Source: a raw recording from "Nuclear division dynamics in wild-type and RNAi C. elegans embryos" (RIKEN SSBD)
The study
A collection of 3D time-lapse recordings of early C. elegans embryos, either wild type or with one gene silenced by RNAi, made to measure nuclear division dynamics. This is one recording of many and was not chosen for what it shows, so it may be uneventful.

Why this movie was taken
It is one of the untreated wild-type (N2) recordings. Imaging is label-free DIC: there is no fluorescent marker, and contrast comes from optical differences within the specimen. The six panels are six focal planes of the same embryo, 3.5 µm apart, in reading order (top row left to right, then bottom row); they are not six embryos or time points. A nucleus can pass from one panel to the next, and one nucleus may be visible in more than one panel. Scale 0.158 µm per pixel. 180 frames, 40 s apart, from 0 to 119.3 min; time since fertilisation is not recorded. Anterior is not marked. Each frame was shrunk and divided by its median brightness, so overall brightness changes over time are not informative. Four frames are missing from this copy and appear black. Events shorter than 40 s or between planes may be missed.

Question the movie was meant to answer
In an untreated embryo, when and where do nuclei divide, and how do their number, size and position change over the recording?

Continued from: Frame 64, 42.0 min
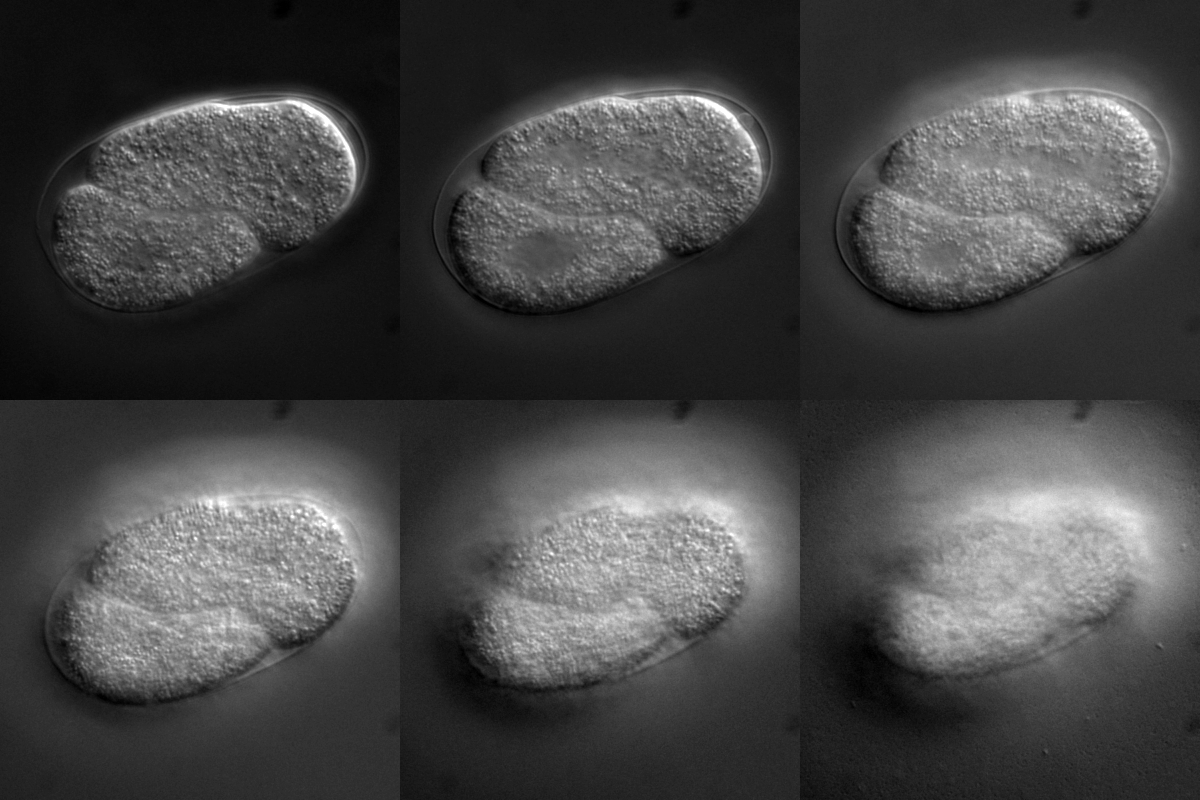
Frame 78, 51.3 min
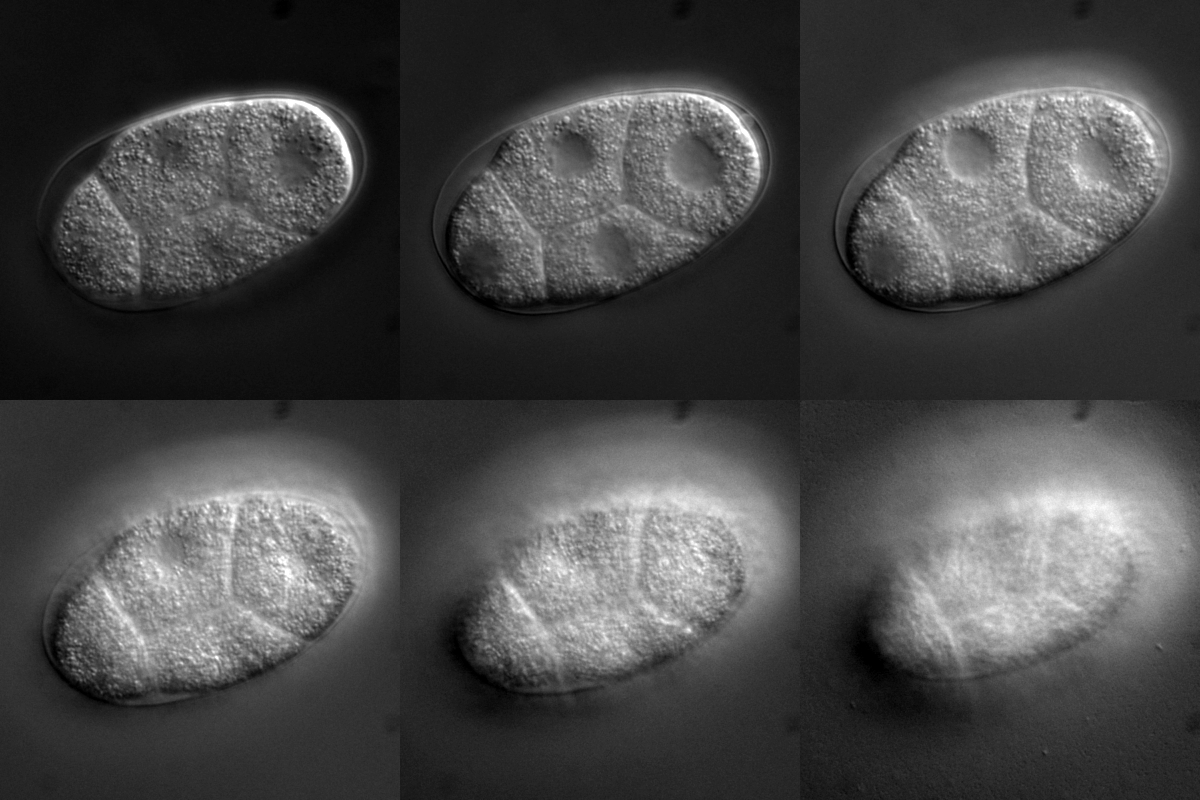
The embryo has completed its second round of division and now has the four-cell rhombus. AB furrows first, with a notch clear at 42.7 min and a boundary plus small re-forming nuclei by 44.0 min. P1's spindle region is lengthwise at 43.3 min, and its furrow appears by 44.7 min, roughly two minutes behind AB's. By 48.0 min boundaries separate ABa (anterior), ABp (dorsal), EMS (ventral) and a smaller P2 (posterior), confirming the predicted dorsal-ventral axis and P1's unequal division.

All four cells then enter interphase. ABa's and ABp's nuclei swell to about 7 and 6 µm; those of EMS and P2 are smaller and fainter, consistent with forming later.

P2 stays rounded until 50.0 min, then flattens against ABp and EMS by 51.3 min, probably as post-division cortical tension falls and adhesion spreads the contacts. In other embryos, P2 uses these contacts to signal to ABp through Notch and to EMS through Wnt; ABa, which does not touch P2 here, escapes that Notch signal.

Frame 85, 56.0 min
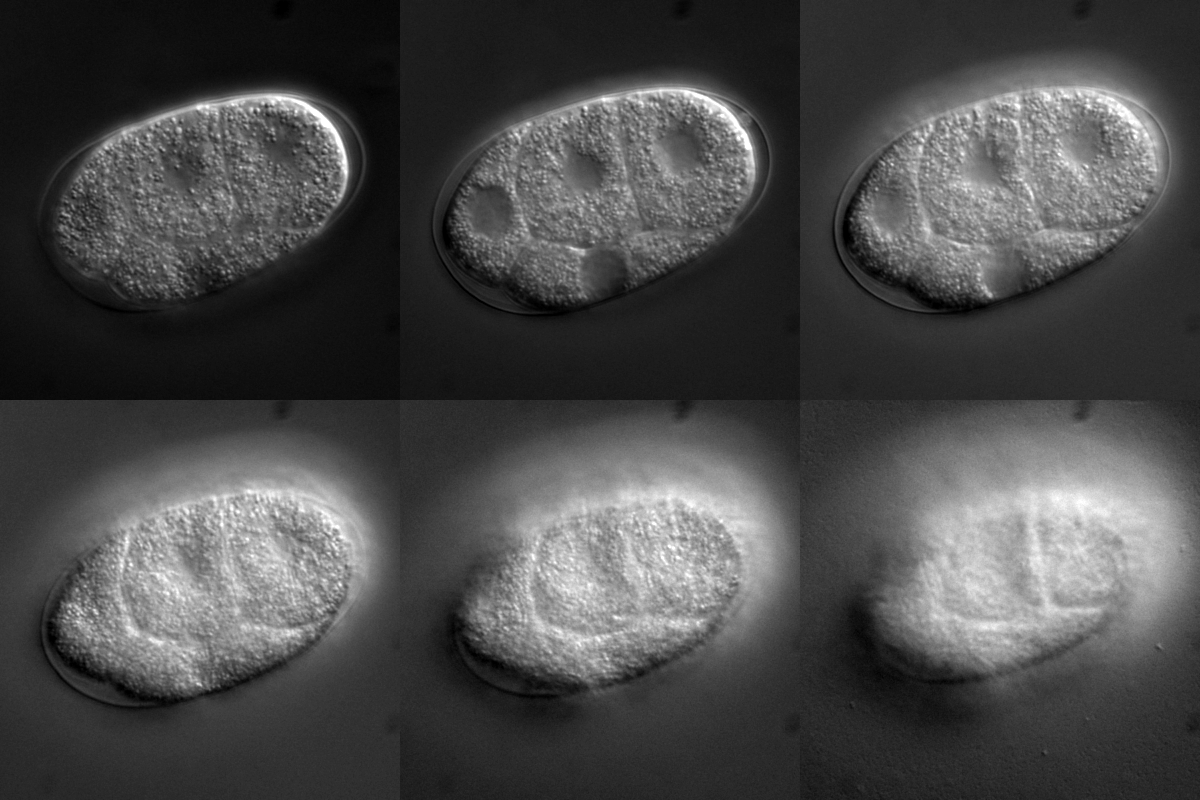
The four-cell embryo is rearranging during interphase, and no cell has visibly begun to divide. P2's nucleus shifts about 8 µm dorsally, roughly 6 µm of it by 54.7 min, as P2's contact with ABp swings to run along ABp's posterior side. EMS flattens into a ventral wedge beneath ABp and part of ABa, and a gap opens between the posterior-ventral surface and the shell. Because ABa and ABp do not make the same turn, a rigid roll of the whole embryo cannot explain this alone. Changing cortical tension and adhesion probably reshape the contacts; ABp's rounded outline suggests it is now relatively stiff.

The nuclei of EMS and P2 become sharper and reach about 6 to 7 µm, consistent with continued nuclear import. EMS's nucleus shifts to the ventral cortex. ABa's and ABp's nuclei keep growing to about 8 µm at 54.0 min, then begin to shrink, and ABp's outline becomes less regular by 56.0 min, perhaps an early sign of prophase. In other embryos, the AB pair divides before EMS and then P2.

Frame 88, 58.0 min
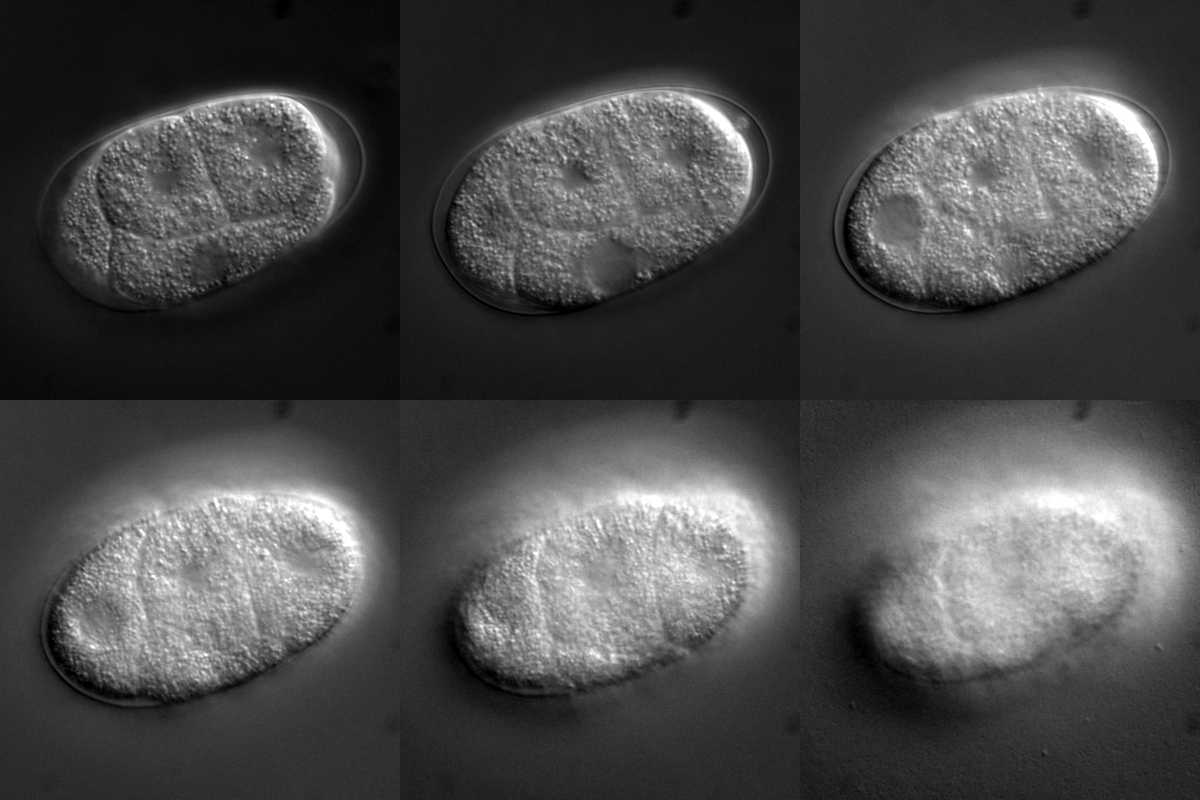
ABa and ABp have probably entered mitosis together. Their nuclei, round discs of about 6 to 7 µm at 56.0 min, shrink and lose their clean edges from 56.7 to 58.0 min, leaving small granule-poor patches, so their envelopes are probably breaking down. This supports the earlier hint of prophase in ABp. By 58.0 min each patch recurs at nearly the same place through several planes, with granules converging on it. That would fit spindles seen nearly end-on, along the left-right axis, although out-of-focus blur could mimic this. No furrow is visible.

EMS and P2 keep sharp, intact nuclei, so they lag as expected. After 56.7 min EMS's nucleus moves about 1 to 2 µm shallower while P2's moves about 2 to 3 µm deeper. The EMS boundary also fades from the deep planes and becomes crisp in the first. A focus shift cannot move nuclei in opposite directions, so the embryo probably rolls about its long axis inside the shell, perhaps combined with cells sliding past one another.

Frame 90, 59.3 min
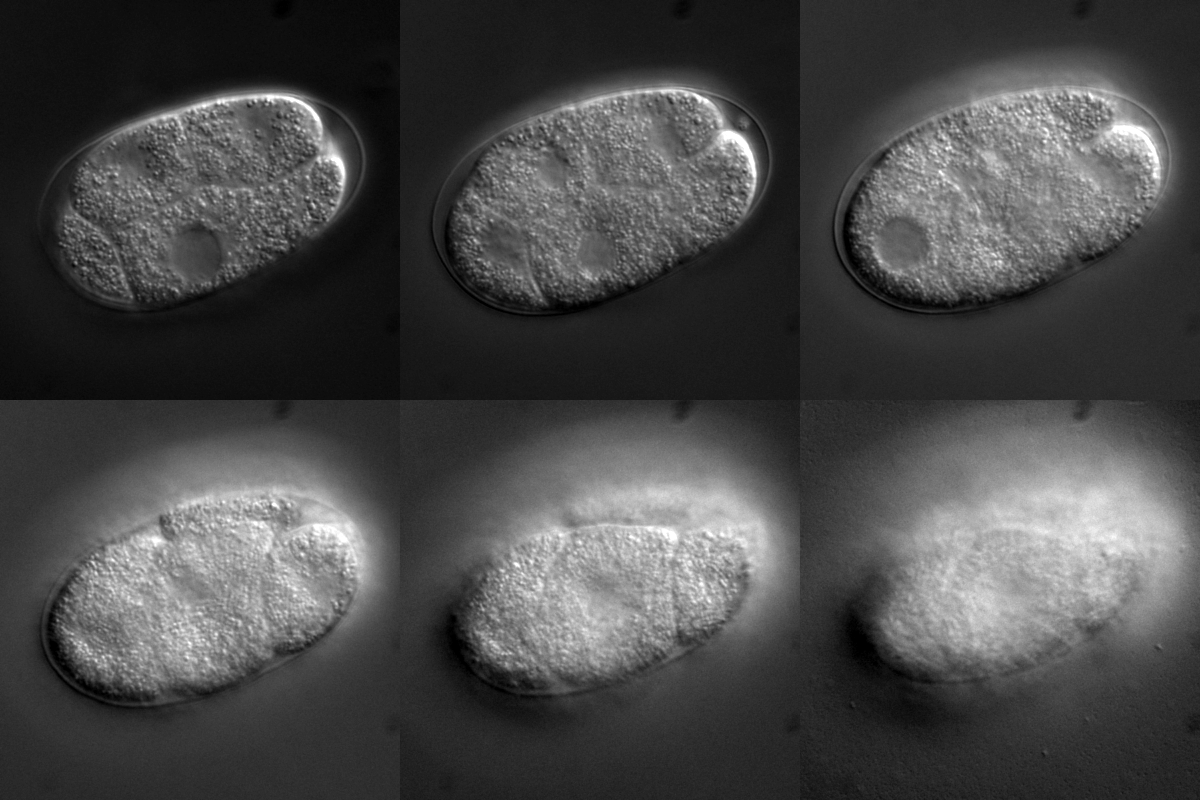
ABa and ABp have probably gone through anaphase and are now undergoing cytokinesis together. At 58.7 min the first indentation shows on ABa's dorsal side in the fourth plane. By 59.3 min a deep cleft splits ABa's anterior end in the first three planes, and a furrow line runs beneath a dorsal strip of granular cytoplasm over both cells in the fourth. Single granule-poor patches give way to separate ones in shallow and deep planes, supporting the end-on spindle reading. No daughter nuclei are resolved yet.

Both divisions look skewed the same way, with the shallower daughters more dorsal and posterior than the deeper ones. In other embryos, chiral actomyosin flows tilt these spindles so that left daughters lie more anterior. If the first plane is nearest the viewer, this skew has the normal handedness. Some of the dorsal offset probably comes from continued rolling, since EMS's nucleus keeps moving shallower and about 2 µm inward from the ventral edge.

EMS and P2 retain intact interphase or early-prophase nuclei.

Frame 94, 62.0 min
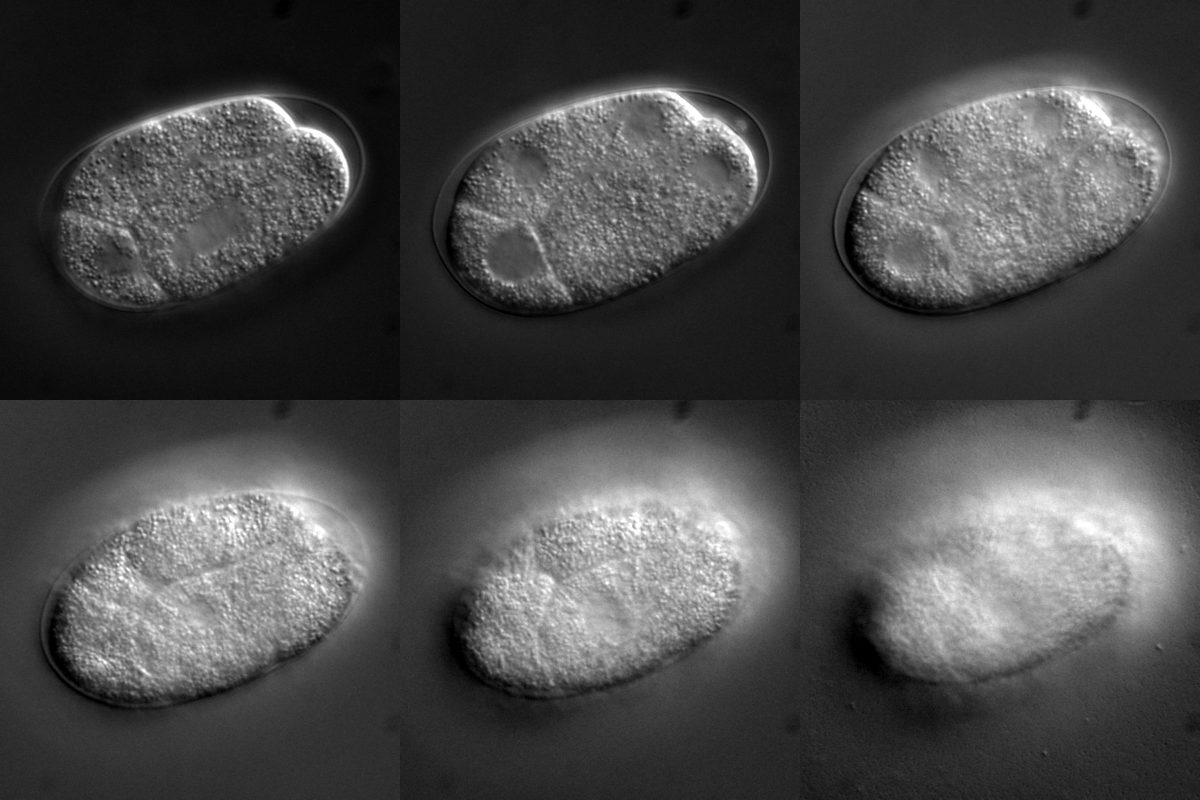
The embryo now has six cells, with both AB divisions complete and EMS in mitosis. Four smaller granule-free discs have appeared by 62.0 min, one in each AB daughter. Three are clearest in the second plane, and ABp's deeper daughter shows its disc in the fifth, so both divisions did separate chromosomes in depth.

EMS's nucleus is still round at 60.6 min, blurs at 61.3 min, and by 62.0 min is replaced by a granule-poor barrel along the anterior-posterior axis. Its cross-stripes may be aligned or separating chromosomes; no furrow is visible. In other embryos, Wnt and Src signals from P2 orient this spindle, allowing EMS to divide into MS and E. The lengthwise barrel fits that.

P2 remains in interphase or early prophase, its nucleus large and intact. That nucleus moves about one plane shallower, reversing its earlier drift, while the dorsal AB daughters extend deeper. The long-axis roll therefore seems to continue and now carries P2 too.

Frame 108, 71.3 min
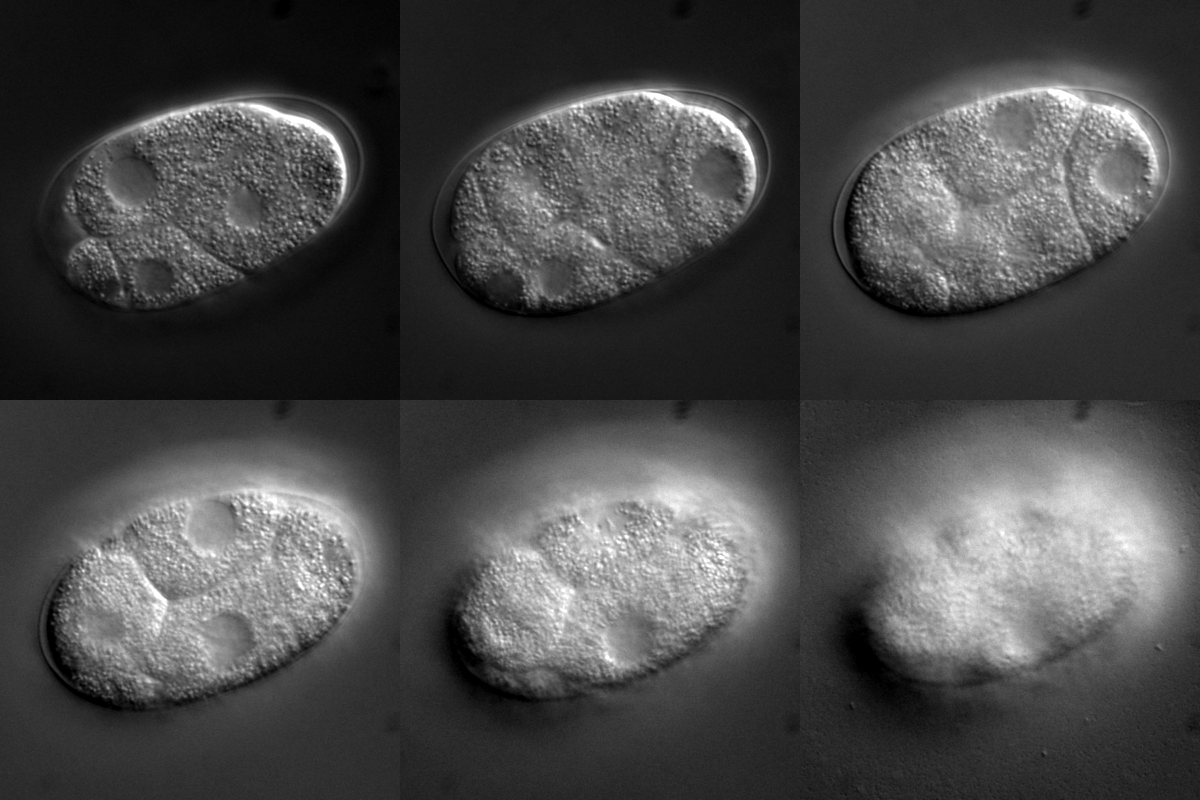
The embryo has reached eight cells: EMS has divided, followed by P2, while the four AB daughters stay in interphase. EMS furrows by 64.6 min, confirming that its lengthwise barrel was a spindle. By 68.0 min, MS and E have nuclei anterior and posterior in the first plane.

P2's nucleus persists at 63.3 min. By 65.3 min a long granule-poor zone, probably the spindle, runs roughly dorsoventrally through P2 in the third plane, and a posterior notch marks its furrow at 66.6 min. The division is unequal: small P3 lies ventrally beside E, while larger C sits deeper and more dorsally, its nucleus clear by 71.3 min. In other embryos, P2 reverses its polarity using MES-1 at the EMS/E contact, which places the germline daughter P3 next to the gut founder E; this arrangement fits.

The AB nuclei swell to roughly 6 to 7 µm, consistent with continued import. ABar's dorsal nucleus settles one to two planes deeper, so the roll probably continues.

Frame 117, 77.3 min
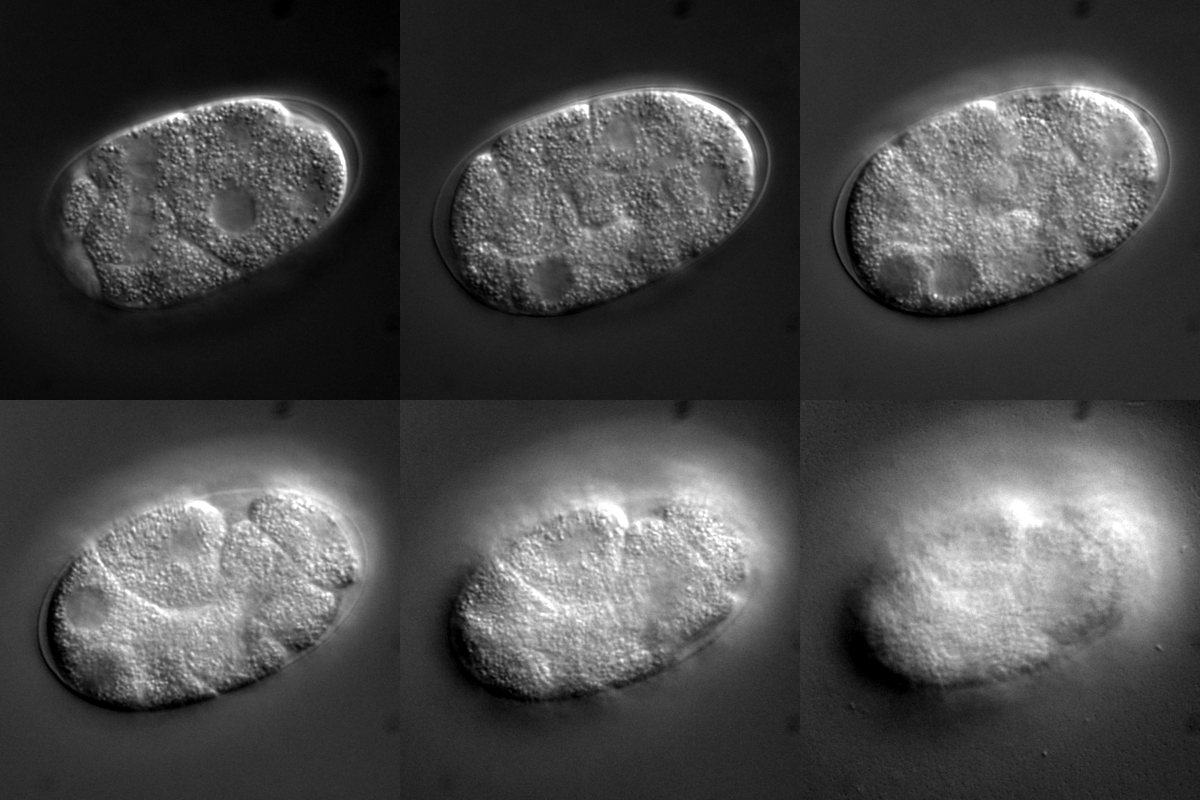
The four AB cells have gone through mitosis nearly together and are dividing, taking the embryo toward the 12-cell stage while MS, E, C and P3 remain in interphase or early prophase. The deepest AB nucleus blurs around 73.3 min and the others follow by about 75 min. The shallow posterior AB cell is probably ABpr: it is the more posterior of ABp's daughters, and in other embryos the left daughter is skewed anteriorly (PMC4269833). Its rounded nucleus gives way by 76.0 min to an elongated granule-poor zone, probably its spindle, and then two separate patches at 77.3 min. Deep clefts appear near the anterior end between 76.0 and 77.3 min, and small pale discs suggest daughter nuclei are re-forming. Not every daughter can be counted yet.

The intact nuclei of the other four cells support their lineage assignments. In other embryos, lineage differences in cell-cycle regulators keep AB descendants synchronous and ahead of these cells.

E and P3 sink about one plane, while MS stays in the first plane and C in the fourth. A simple whole-embryo roll therefore does not explain this; rounding and elongating AB cells are probably displacing their neighbours within the shell.

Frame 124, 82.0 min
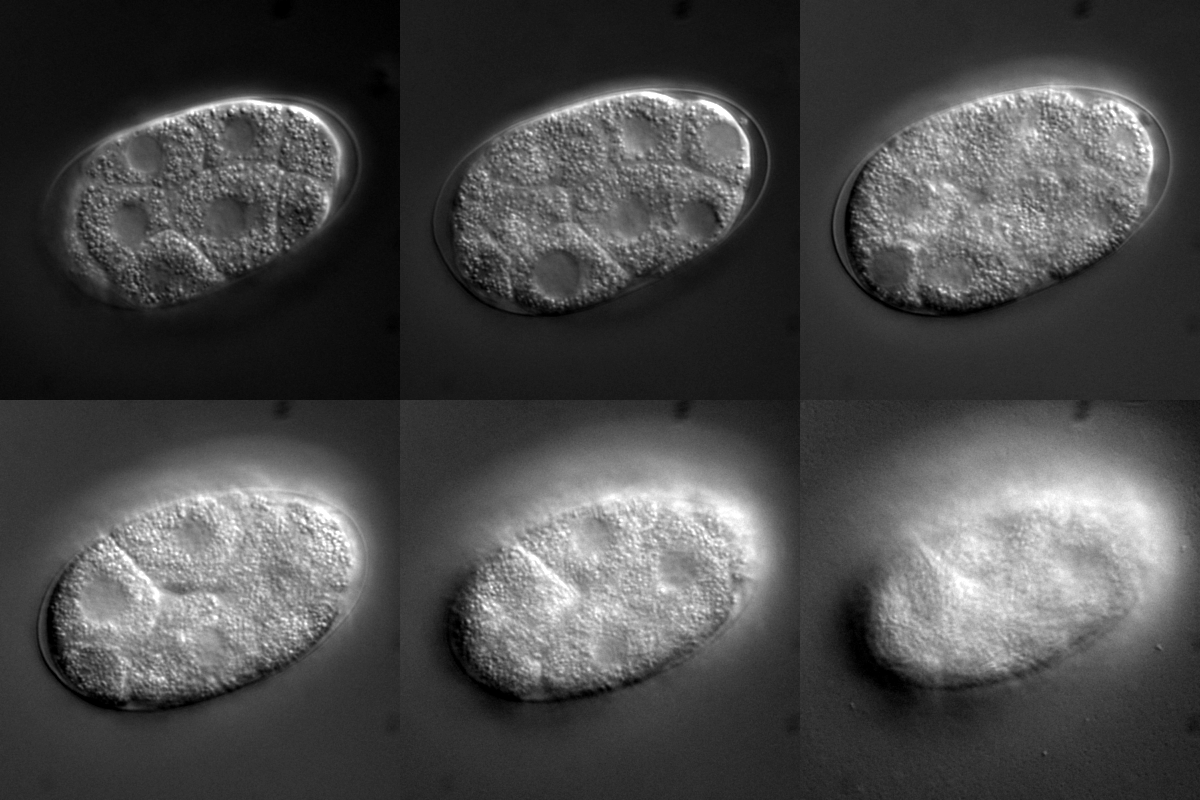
The embryo has reached 12 cells: all four AB cells have finished dividing, and their eight daughters are now in interphase. ABpr's two patches become round nuclei with a clear boundary between the daughters by about 79 min. Across depth I now count five AB nuclei in the first two planes and three in the fifth, alongside MS, E, C and P3, which have not divided. The new nuclei enlarge and sharpen, probably through nuclear import. The deep dorsal-anterior cleft closes over by about 80 min, as the daughters probably relax and adhere after cytokinesis.

E's nucleus stays about 6 µm across while E bulges into the first plane, partly reversing its earlier sinking; MS's nucleus now extends into the second. These opposite shifts favour local cell repacking over whole-embryo rolling. C also enlarges its nucleus, which moves about 3 µm anteriorly. MS and E are probably the next to divide, as in other embryos, but neither has visibly lost its nucleus.

